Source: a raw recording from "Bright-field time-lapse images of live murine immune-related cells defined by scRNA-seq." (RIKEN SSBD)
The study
The depositors filmed single live mouse cells, then isolated each with an automated cell picker and profiled it by single-cell RNA sequencing, which assigned its type. One set covers three cell lines (T cell, leukemia, hematopoietic progenitor); the other covers primary blood CD4+ T, CD8+ T and B cells.

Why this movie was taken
It is one of many recordings pairing a cell's appearance over time with its sequencing-defined type, and was not chosen for a particular event. This cell was assigned to the leukemia line; the three lines were apparently imaged as a mixture (inferred from the file name). Greyscale bright field, one focal plane, Nikon Ti2-E inverted microscope, 20x objective; brightness is optical contrast and depends on focus, not a reporter. 30 frames, 1 min apart, 0 to 29 min. The field is a 32 x 32 µm crop, enlarged 4x (0.08 µm per pixel as shown), with fixed contrast and no frames dropped or averaged. The crop appears re-centred on the cell in each frame (inferred), so travel across the dish cannot be read and surroundings may shift. No treatment or stimulus is recorded; medium, temperature and substrate are unknown. Any other cell in view is of unknown type.

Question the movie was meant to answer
No specific question is stated for this movie; it can be used to ask what shape, outline and internal contrast this cell has, and whether they change over 29 min.

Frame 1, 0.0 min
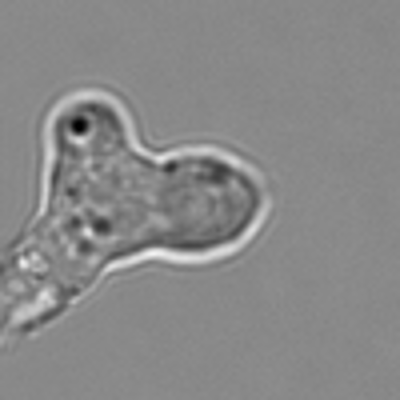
This is a living mouse cell that sequencing later assigned to a leukemia line. Blood-lineage cells of this kind hold their shape by balancing a contractile actin-myosin cortex under the membrane against actin-driven protrusion and adhesion to the substrate. A cell in suspension rounds up, while a polarised or attached one stretches into lobes and tails. Nothing is labelled, so contrast comes from refraction and focus. The movie can ask how outline, internal texture and position behave over 29 minutes without a recorded stimulus; position is readable wherever the faint fixed grain of the background can be followed as the view shifts.

At the start the cell is far from round. It forms two blunt lobes, one about 8 µm across, joined to a thinner arm that leaves the field, so its full extent is unknown. The smooth, continuous edge of both lobes suggests an intact membrane and a tensed cortex. The larger lobe holds a finely textured, rounded region, probably the nucleus, while dense granules, probably lysosomes or lipid droplets, lie in the other lobe and near the junction. The arm has a fainter edge and refractile inclusions, which fits flatter, spread cytoplasm; it could equally be a second cell in contact. This lobed form suggests polarisation or attachment, but one frame cannot show whether the cell is moving.

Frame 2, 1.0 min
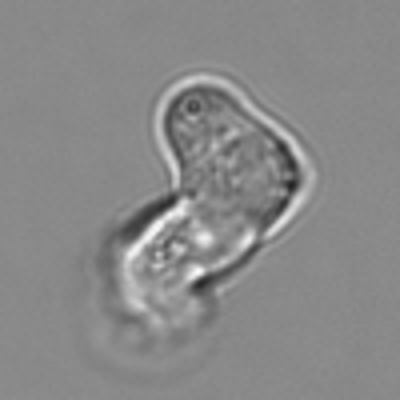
The cell is remodelling its whole outline within one minute, too fast for growth and typical of actomyosin-driven, amoeboid shape change. The deep cleft between the two lobes has nearly flattened, leaving one broad body. Against the fixed background grain, the tip of the larger lobe stays within about 1 µm of its place while the granule-bearing lobe swings about 5 µm toward it. So the cleft closed because that lobe moved over, probably with cytoplasmic flow, rather than because the larger lobe was drawn in. The granule is fainter, perhaps because it changed height.

The arm now ends inside the field and has vacated a few micrometres of ground it covered at 0 min, so it has shortened or been drawn along. Its edge contrast reverses abruptly where it meets the body, and its tip blurs into diffraction rings, so it lies at a different height from the body. This weakens the earlier idea of flat, spread cytoplasm. In migrating leukocytes a raised, granule-rich rear is often a uropod, which would fit while the arm lies on the trailing side, but one minute of movement does not settle polarity. A second cell in contact remains possible, as does a free-floating part.

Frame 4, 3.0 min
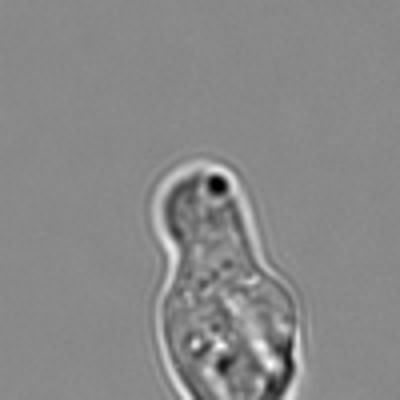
The cell sets off with its tapered end leading and its granule-bearing tip behind. At 2 min the bend is gone and the cell is about 27 µm long, tapering away from the granule. It has moved about 8 µm in that minute, and in the next the tip travels about 15 µm in the direction of the tapered end, judged against the fixed background grain. By 3 min a neck about 6 µm wide separates the blunt tip from a body about 11 µm wide whose leading end is outside the field. Probably local actomyosin contraction narrows the rear and pushes cytoplasm, and perhaps the nucleus, forward; the nucleus is not clearly resolved.

The refractile granules that sat in the arm now lie inside this wide body, under a nearly continuous, smooth rim. This makes a second cell unlikely: the arm was part of this cell and has become its front, not the raised rear suggested at 1 min. The granule-bearing tip is the better uropod candidate, since in other migrating leukocytes the uropod trails opposite an actin-rich front (PMC2808253). The tip granule persists, its darkening fitting a focus change.

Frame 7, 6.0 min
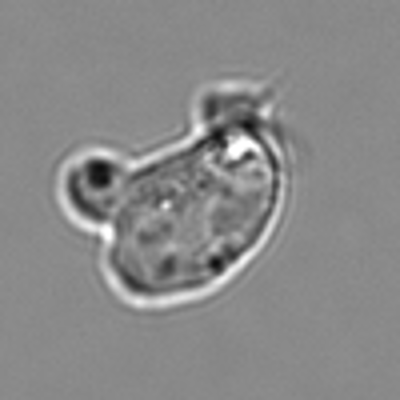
The cell keeps one stable pole behind it while the rest of its body repeatedly protrudes and retracts in front. It runs about 15 µm per minute to 5 min, then slows to about 6 µm and swings sideways, always with the granule-bearing tip trailing. From 5 min that tip is a round knob about 5 µm across, set off by a sharper cleft. Meanwhile the main body bulges at 4 min, spreads by 5 min into a side lobe and an extension beyond the field, then gathers into an oval about 17 by 10 µm. Its thin, blurred edges, on the side lobe at 5 min and as an angular flap away from the knob at 6 min, look like raised actin-rich ruffles or lamellae, out of focus because they lift off the focal plane.

The knob is therefore probably a contractile, uropod-like rear, and the changing body the front. Myosin contraction probably holds the neck while actin assembly tests new directions, and the swing between 5 and 6 min is a real change of heading. The knob could instead be a stable bleb or an attached fragment that is towed along.

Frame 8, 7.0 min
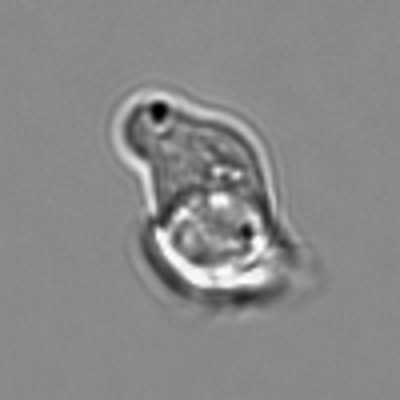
The cell turns: it abandons the side that bore the angular flap and travels toward its far half, which it lifts out of the focal plane. Against the fixed background grain the body's centre shifts about 12 µm in this minute while the granule-bearing pole follows by only about 6 µm, so the body swings round and the pole stays behind. The knob's neck has opened: one side now runs smoothly into the body and the other keeps only a shallow notch. Probably the cortical constriction there relaxed and cytoplasm re-entered. This argues against the attached fragment proposed earlier and makes a sealed-off bleb less likely, while a uropod-like rear still fits.

At the leading end, edge contrast reverses sharply around a rounded region about 9 µm across, so this part sits at a different height from the knob half, which stays in focus. The cell's footprint also shrinks by about an eighth, so volume has probably moved into depth by contraction or partial detachment. The rounded region may house the nucleus, but a raised, folded-over lobe would look similar. The angular flap is gone; a faint fringe beside this end may be its remnant or a new ruffle.

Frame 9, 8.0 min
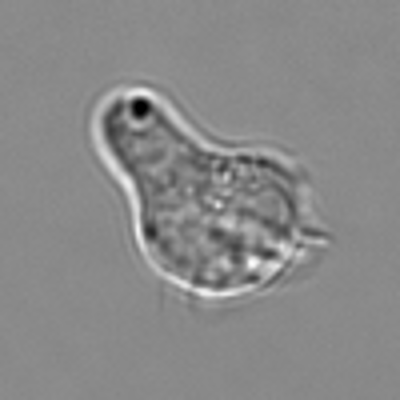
The cell lowers its raised half back toward the level of the rest and becomes pear-shaped, with a slimmer granule-bearing pole feeding into a broad body. It also slows, advancing about 4 µm toward the broad end. Within a minute the strong contrast reversal around the far half has given way to a thin, mostly continuous rim, so nearly the whole outline now lies near one height. The rounded region seen at 7 min no longer stands out, which favours a raised lobe over the nucleus there.

The persistent pole is now a smooth arm about 5 to 6 µm wide, and the shoulder beside it has become concave. Probably cortical contraction narrowed this side and moved cytoplasm into the body, now about 12 µm across, where small granules are scattered. Because the pole still trails, a uropod-like rear fits.

Opposite the pole, a thin veil and a spike about 2 to 3 µm long project from the body on its leading side. They are more likely a ruffle and filopodia at the front than a retraction fibre, though a remnant of the withdrawn flap cannot be excluded.

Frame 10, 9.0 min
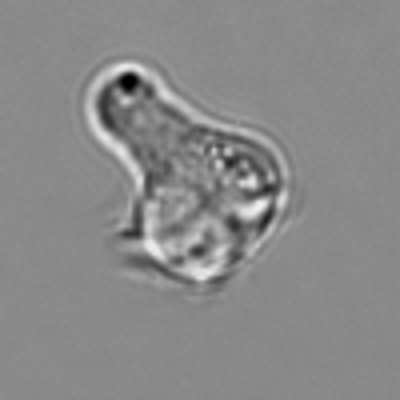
The cell all but stops, moving less than 1 µm in this minute, and shifts its protrusive activity to another side of the body while keeping the granule-bearing pole almost unchanged. The spike and veil opposite the pole have gone, leaving a smooth rim there. New blurred flaps reach about 2 to 3 µm from the flank near the arm's base, and the edge contrast beside them has reversed, so this flank probably lies at a different height. Actin assembly has probably moved here and raised a ruffle or lamella, although a roll of the cell about its long axis could also carry an existing flap into view.

The loss of the spike, together with the pause, means that it did not mark a stable front. The arm stays about 5 to 6 µm wide, consistent with a persistently contractile, uropod-like rear. Refractile granules now gather nearer the smooth shoulder, beside a bright crescent about 3 µm long: perhaps a membrane fold or a vacuole edge. Cytoplasmic flow or rolling could have shifted them.

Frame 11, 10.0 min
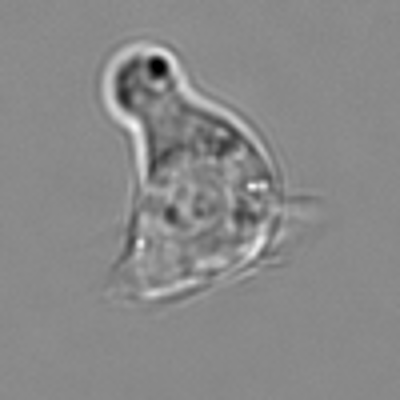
The cell spreads its broad end into a fan while the granule-bearing pole tightens back into a knob, so the two ends look more distinct than a minute ago. It still creeps only about 2 µm, with the pole trailing. The arm now has a head about 5 to 6 µm wide on a slightly narrower neck of about 4 to 5 µm, probably because cortical myosin re-tightened there; the repeated loosening and narrowing since 6 min fits a contractile, uropod-like rear.

At the leading side the body ends in a wide, shallow arc. The flaps near the arm's base have gone, and a thin veil marks the corner further along that flank, while faint spikes reach about 3 µm from the opposite flank. Actin assembly has probably widened the front ahead of any real advance, though the spikes could be retraction fibres or folds brought into view by rolling.

The crescent has disappeared, favouring a transient fold over a stable vacuole. A rounded region about 6 to 7 µm across, with dark spots, now shows mid-body: probably the nucleus with nucleoli, brought into focus as the body flattened or turned.

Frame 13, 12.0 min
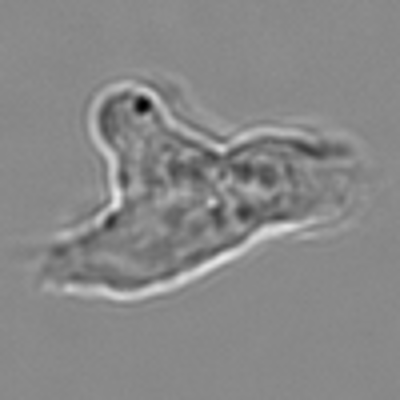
The cell splits its broad front into two opposing arms, so it is now three-pronged, with the granule-bearing pole as the side branch. The fan's two corners move apart, from about 16 µm to 21 µm at 11 min and 25 µm now. Travel resumes as this happens: the cell advances about 8 µm fan-first to 11 min, then moves about 6 µm sideways toward the wider arm by 12 min, so that arm is already taking the lead. Both arm tips are blurred, probably because actin-rich lamellae there lie off the focal plane. Other amoeboid cells also split a front into a Y, after which one branch retracts and the other remains (PMC2668753).

The pole briefly left focus at 11 min, its granule reversing contrast, then returned as a rounded lobe on a wider base. Its survival on the trailing side again argues for a stable, uropod-like rear, though probably with a looser neck. A sharp cleft now separates it from the wider arm, perhaps marking local cortical tension.

Larger granules reach into this wider, 7 µm arm, while the narrower arm stays finely textured, so cytoplasm has probably flowed unevenly. The rounded region at 10 min no longer stands out, leaving its identification as the nucleus uncertain.

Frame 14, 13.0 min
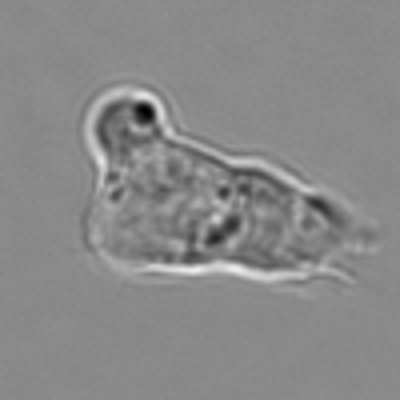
The cell resolves its three-pronged shape by running toward its wider, granule-bearing arm and drawing in the narrower one. It covers about 12 µm in this minute, straight toward the wider arm, so that arm has become the leading edge and the heading has swung by more than a right angle from the fan-first advance at 11 min. The narrow arm has become a blunt, rounded corner beneath the pole, and the body is a wedge about 22 µm from that corner to the opposite tips. Myosin contraction probably retracted the losing arm, as happens between competing protrusions in migrating dendritic cells (PMC7265309). The corner's faint, blurred rim, however, means that part of the arm could have folded out of focus.

The leading arm tapers and frays into thin projections, more likely filopodia or ruffles seen edge-on than retraction fibres, since the cell is moving that way. The sharp cleft has opened into a shallow shoulder, so any cortical constriction there was brief.

The pole, carried along about 11 µm, re-rounds into a knob about 5 to 6 µm wide around its granule, again fitting a uropod-like rear. A pair of dark granules, probably lysosomes or lipid droplets, stands out mid-body, through either cytoplasmic flow or a focus change.

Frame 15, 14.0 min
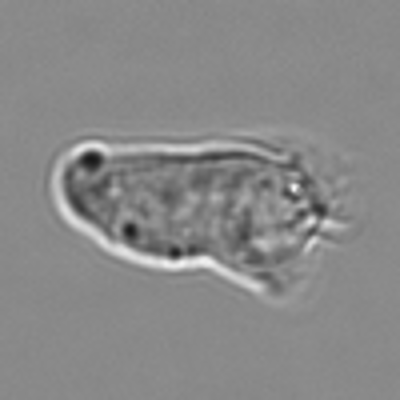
The cell completes its return from three prongs to one axis and runs along it: it advances another 12 to 13 µm in this minute, with the spiky, ruffled end leading and the granule-bearing pole directly behind. The blunt corner left by the narrow arm has gone, and a crisp, continuous rim runs along that flank. This favours real retraction, probably by cortical myosin, over the out-of-focus fold considered at 13 min, although a roll could also hide part of it. The body is now about 22 µm long and 10 µm wide.

The knob has merged into a broad, blunt end that keeps its granule, so the constriction comes and goes while the pole persists as the rear. The opposite end has rounded up instead of tapering away. It bears a fan of fine spikes about 2 to 3 µm long and a blurred flap at one corner, probably filopodia and a lamella. Their place on the leading side makes retraction fibres unlikely.

The mid-body granule pair is no longer there, and dark granules now lie along one flank toward the granule-bearing pole, perhaps carried by cytoplasmic flow or rolling.

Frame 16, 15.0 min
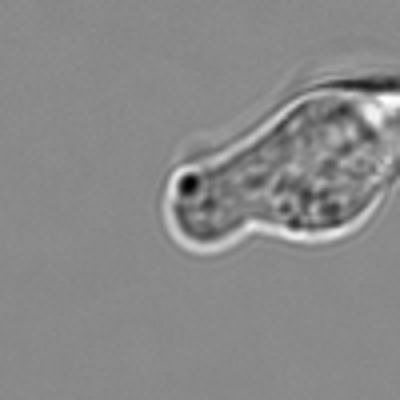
The cell pinches its granule-bearing pole back into a knob and re-extends its other end while it keeps running: the pole is drawn forward about 10 µm in this minute, toward the far end. The knob is about 6 to 7 µm wide, with a sharp notch on one flank, while the opposite flank runs straight into a body about 11 µm wide. Probably cortical myosin tightened mainly on the notched side, since a symmetric ring would indent both. This asymmetric, recurring neck at the trailing end again fits a uropod-like rear.

Dark granules now crowd the wide body beyond the neck, and those along the notched flank lie farther from the pole, so contraction has probably pushed cytoplasm forward, though rolling could also expose them.

The leading end leaves the field, so its spikes can no longer be followed. Edge contrast reverses there beside a very refractile patch, suggesting a raised extension or fold. The body's rim also curves inward nearby, so contact with a second cell cannot be excluded.

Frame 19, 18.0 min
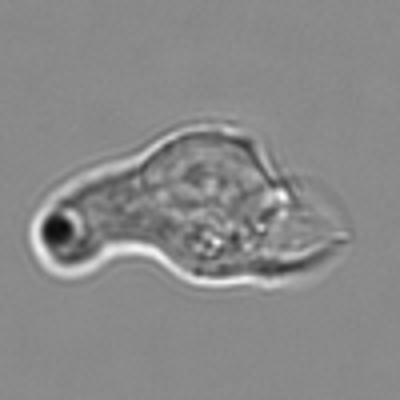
The cell repeats its split-and-choose cycle: it opens two fronts, withdraws one, and moves along the other. At 16 min, after its pole has advanced another 14 µm or so, it is again three-pronged, with arm tips about 20 µm apart, one edged by a frilly, ruffled veil and the other creased by a fold. By 17 min the ruffled arm has shrunk to a crisp-rimmed corner, and by 18 min the corner is gone, probably through myosin-driven retraction. As at 13 min, the arm nearer the cytoplasmic granules survives, and the cell travels toward it, about 8 µm to 17 min and then only about 4 µm as it slows.

That arm now ends in a thin, nearly granule-free sheet about 6 µm long with curled, refractile edges. Granules stop at its base, as expected if dense actin excludes organelles, so it is probably a lamella.

The pole persists and trails throughout, supporting a uropod-like rear. Its granule looks wider, about 2.2 µm against 1.4 µm at 15 and 17 min, but defocus could explain this as well as swelling. With the whole cell visible and no neighbour, the contact with a second cell considered at 15 min is now unlikely.

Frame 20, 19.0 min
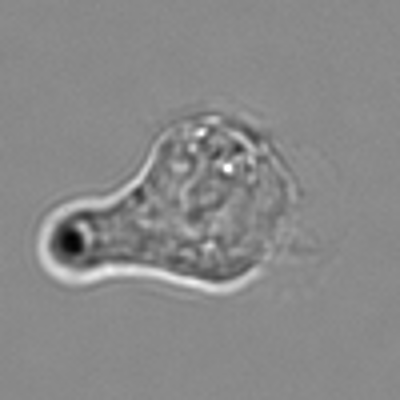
The cell nearly stalls, advancing only about 2 µm, and rounds its far half into a broad dome about 14 µm wide while the granule-bearing pole stays a knob on a neck now about 5 µm across. The thin sheet no longer stands out, and the sharply visible body has shortened from about 25 to 21 µm. The dome's edge lies only 1 to 2 µm ahead of where the granular body ended at 18 min, so the cell has not flowed into the whole sheet. Probably the lamella was largely withdrawn by myosin contraction, but faint streaks and a very weak outer arc beyond the dome suggest that some of it may remain, lifted out of focus. So winning the earlier split has not yet carried the cell far.

The refractile granules now cluster on the opposite flank, several micrometres from where they lay. Rolling of the far half would explain this and the reversed edge contrast beside them; cytoplasmic flow could contribute. The pole granule keeps the same body-facing crescent, so that end probably turned little. It still looks about 2 µm wide, so swelling and defocus remain equally open.

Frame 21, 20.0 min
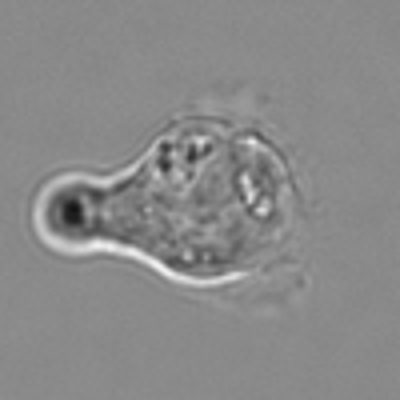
The cell stays slow, advancing under 3 µm, while it tightens the neck of its granule-bearing pole and sends thin protrusions from both flanks of its domed far half. The overall length stays near 21 µm. Both sides of the neck now indent, narrowing it slightly to just under 5 µm, so cortical tension there is probably more ring-like than the one-sided pinch at 15 min. No new front has been chosen, and what movement there is still carries the dome first and the pole last.

Faint, blurred veils reach about 2 to 4 µm beyond the dome on opposite flanks, probably actin-rich lamellae or ruffles lying off the focal plane. They could include sheet left from the 18 min front, but the flank near the dark granules showed no such veil a minute ago. A shallow notch splits the dome's edge, perhaps an early division into two lobes or a membrane fold.

Granules now form a dark group at the shoulder and a bright one in the far lobe, probably at different heights; rolling or cytoplasmic flow could have separated them. The pole granule still looks close to 2 µm wide, with softer edges, so its apparent enlargement since 18 min persists and does not yet separate swelling from a change of height.

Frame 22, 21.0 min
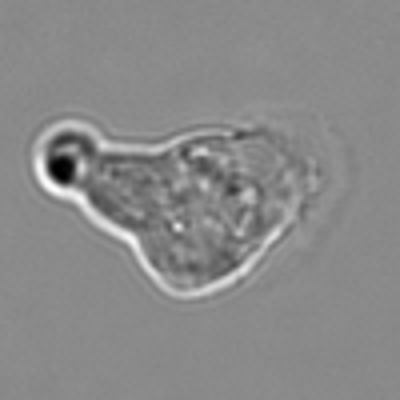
The cell gets moving again: it gathers its scattered protrusions toward the end opposite the granule-bearing pole and advances about 7 µm that way, while its body bulges to one side. The flank veils of a minute ago are gone, and a crisp rim now bounds the bulging flank. In their place a very faint, broad arc lies about 3 µm beyond the leading end, probably a thin actin-rich lamella off the focal plane. A single front opposite the pole is therefore active again, although rolling could have moved some existing sheet there. The notch has disappeared, so it was a fold or a brief indentation rather than the start of another split.

The trailing knob has shrunk slightly on a neck now about 4.5 µm wide, with a sharp corner further along the bulging side, which suggests uneven cortical contraction pushing cytoplasm into that flank. The pole granule sits off-centre and still looks about 2 µm wide, so it has changed little since 18 min. The shoulder and far-lobe granule groups have lost their separation, probably through cytoplasmic flow or rolling.

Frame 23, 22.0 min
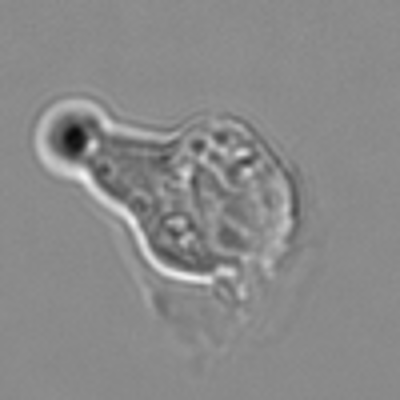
The cell speeds up along its axis, covering about 10 µm away from the granule-bearing pole, and opens a new thin front on the flank that was bulging. The faint arc beyond the leading end is no longer distinct, and a creased veil now reaches about 5 to 6 µm from that flank, with refractile folds at its base. Actin assembly has probably shifted there, making a ruffled lamella off the focal plane, although rolling could have carried existing sheet into view. So the front at the far end did its work during this minute, while the flank veil may prepare a turn.

The far half now has a dark, contrast-reversed rim while the flank toward the pole stays crisp, so the two probably lie at different heights. Linear creases across it fit membrane folds better than a clear nuclear edge.

Ring-like bodies about 1 to 2 µm across now show in the cytoplasm, perhaps vacuoles or macropinosomes, though a focus change could equally reveal granules this way. The knob persists behind on a neck still near 4 to 4.5 µm, its broader, softer rim suggesting a small change in height.

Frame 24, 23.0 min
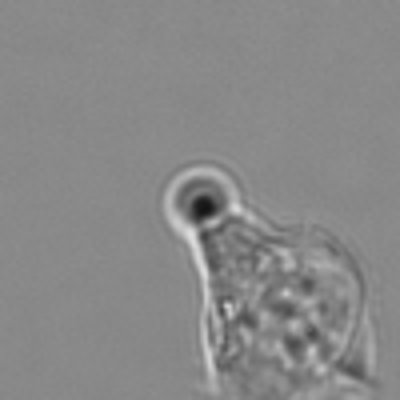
The cell turns toward the flank that bore the sheet a minute ago and advances about 11 to 12 µm, trailing its knob. Its bulging flank straightens and the body widens steeply from the knob to about 12 to 13 µm before running out of the field. The heading swings by roughly 45 degrees or more toward that flank, as expected if the lamella there became the new front and the body flowed into it; the smooth rim there now continues past the view where the bulge used to curve back. The front itself is hidden, so its shape cannot be judged.

A second line runs just inside the straightened rim, and a thin, creased flap lies beyond the opposite flank: probably folded membrane or lamella, exposed by spreading or rolling. Dark granules are now scattered across mid-body, and the ring-like bodies of 22 min cannot be recognised, which favours a focus effect over stable vacuoles.

The knob hardly changes, still about 6 µm wide on a neck near 4.5 µm, with its granule now close to the neck. So the uropod-like pole keeps its constriction at the rear while the body reorganises and turns.

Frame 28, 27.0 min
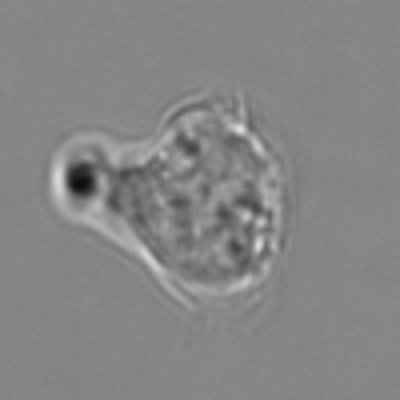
The cell runs in a nearly straight line, about 27 µm in three minutes to 26 min, with the knob directly behind, so the turn at 23 min produced a front that lasted. The leading end, back in view at 24 min, is rounded and fringed by faint, ruffled veils, probably lamellae. The body bulges sideways at 25 min, forming a concave flank, and draws in or absorbs that lobe by 26 min, probably through actin protrusion followed by myosin contraction, without leaving its course. By 27 min it has shortened and broadened from a pear about 23 µm long to a compact body about 15 µm wide and 19 µm long including the knob; its last displacement could not be resolved.

A smooth-edged region about 9 µm across at 24 min, with granules lined up outside it, is the best nuclear candidate so far, though it does not stay clear.

A second, offset outline follows the far flank at 25 min and almost the whole cell at 26 min, not the knob alone, so the cell has probably changed height as a whole; a bleb of the knob is not needed to explain it. At 27 min the knob's soft, wide rim and the granular cytoplasm stopping short of it fit a tilted or lifted rear. Spikes and a line running beyond the body could be filopodia, folded sheet or retraction fibres.

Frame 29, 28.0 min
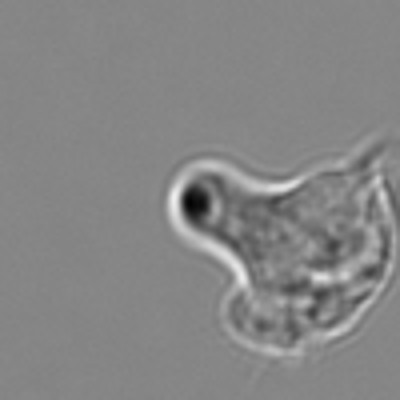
The cell advances only about 3 µm while it spreads its compact body into a hammerhead-like fan about 18 µm across and opens the neck of its granule-bearing pole, which still trails. A rounded lobe about 5 to 6 µm wide now bulges beside the arm, meeting it at a sharp cleft, while a thin flap or spike projects from the opposite corner to the edge of the field. Actin-driven protrusion has probably widened the body sideways. The lobe lies on the flank where a line ran beyond the body at 27 min, so that line may have been a folded sheet that has since filled with cytoplasm, although rolling could also expose such a lobe.

The former neck has widened toward the body, and textured cytoplasm reaches the pole granule again, probably because cortical tension there relaxed. The pole's rim is crisp and single again, as expected if the cell or its rear had been tilted or lifted at 26 to 27 min. Dark granules and bright creases run across the body toward the lobe, fitting cytoplasmic flow or membrane folding. Whether this is another split between fronts is not yet clear.

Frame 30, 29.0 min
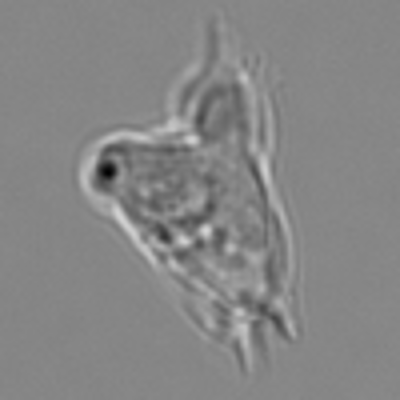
The cell splits its fan into two opposing fronts, becoming three-cornered again as at 12 and 16 min, so the widening at 28 min was the start of another split. The protrusions now span about 28 to 29 µm tip to tip. One is a blurred, nearly granule-free arm with doubled edges, probably a raised actin-rich lamella; the other frays into spikes and folds, perhaps filopodia, ruffles or retraction fibres. The rounded lobe and its cleft have given way to a straight flank edged by a thin veil, so that lobe was probably drawn out into this second front or flattened, though rolling could contribute.

The granule-bearing pole has lost its neck and become a blunt corner, probably as cortical tension eased and cytoplasm refilled it. Its granule looks about 1.3 µm wide, against 2.2 µm a minute earlier; so quick a return to the width of the first minutes fits a change of height, not swelling. A rounded region about 6 to 7 µm across, bordered by granules, may be the nucleus, but its edge is incomplete and it lies close to the pole.

The recording ends before either front wins, and the displacement in this last minute could not be resolved. Over 29 minutes this pole persisted while fronts formed and withdrew within minutes.

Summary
This leukemia-line cell migrates as a fast amoeboid cell with one persistent rear and a restless front. Judged against the fixed background grain, it travels about 8 µm per minute, ending about 149 µm from its start at 26 min after a path of about 208 µm. The granule-bearing pole trails in every one of the 27 one-minute intervals that could be resolved, which supports a uropod-like rear. Probably actin assembly pushes out lobes and thin sheets while cortical myosin constricts and retracts them; neither is labelled. From bilobed at 0 min, the cell becomes elongated by 2 min and runs with its tapered end leading. From 5 min its pole is a necked knob, loosening at 7, 14 and 28 to 29 min and pinching again at 10, 15 and 19 to 23 min.

Movement alternates between runs and pauses. The cell nearly stops at 8 to 10 min, splits into three prongs by 12 min, turns, and runs 12 µm per minute along the surviving arm. It splits again at 16 min, follows one arm, and slows at 18 to 20 min. It then speeds up, opens a veil on one flank at 22 min, turns toward it, and runs about 27 µm nearly straight from 23 to 26 min. It moves little from 27 to 28 min as it compacts and fans out, and a third split at 29 min remains unresolved.

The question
The movie answers clearly for outline and partly for internal contrast, and it also shows travel. The cell is seldom round and has no fixed shape: it is bilobed at 0 min, pear-shaped at 8 min, elongated at 14 min, knobbed at 21 min and three-cornered at 29 min. The crisp rim around the trailing pole contrasts with blurred, spiky or veiled edges ahead. Inside, one dense granule stays at the pole while others redistribute between frames. A nuclear outline shows only uncertainly, best at 24 min. Focus, height and rolling confound granule contrast and apparent size. Four other cells of the study (two of this line, one T-line, one progenitor) moved a median of only 1 to 2 µm per minute by the same measure, so fast running is a state of this cell, not a signature of the leukemia line. Passive drift is unlikely, because heading changes with the cell's own polarity, but no neighbour is in view to exclude it.

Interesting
1. The pole keeps a dense granule and stays at the rear for the whole track. It could be a lysosome, lipid droplet or ingested particle; lysosomes do gather in the uropod of migrating dendritic cells and support myosin contraction there (PMC8184920). Rear position is clear, granule identity is not. Lysosome and lipid dyes with myosin and ezrin-radixin-moesin reporters would test this.

2. The cell repeatedly splits its front without a recorded stimulus (12, 16 and 29 min), and in both resolved cases it then travelled along the arm nearer the granules. The first of these splits accompanied a turn of more than a right angle. Organelle, nuclear or centrosome position might bias the choice; in dendritic cells, protrusions remote from the microtubule organising centre are retracted (PMC7265309). Confidence is high for splitting and travel, low for bias, since two cases may be chance. Actin, nuclear and centrosome labels in many cells, with and without a chemoattractant gradient, would test it.

3. Neck width and speed both vary over minutes, perhaps through pulsed cortical contractility. They are not simply coupled: the neck is narrow in the slow phase at 19 to 20 min and in the fast phase at 22 to 24 min. Confidence is moderate, because tilt can mimic narrowing. Faster volumetric imaging with a myosin reporter, plus ROCK inhibition, would separate contraction from rolling.

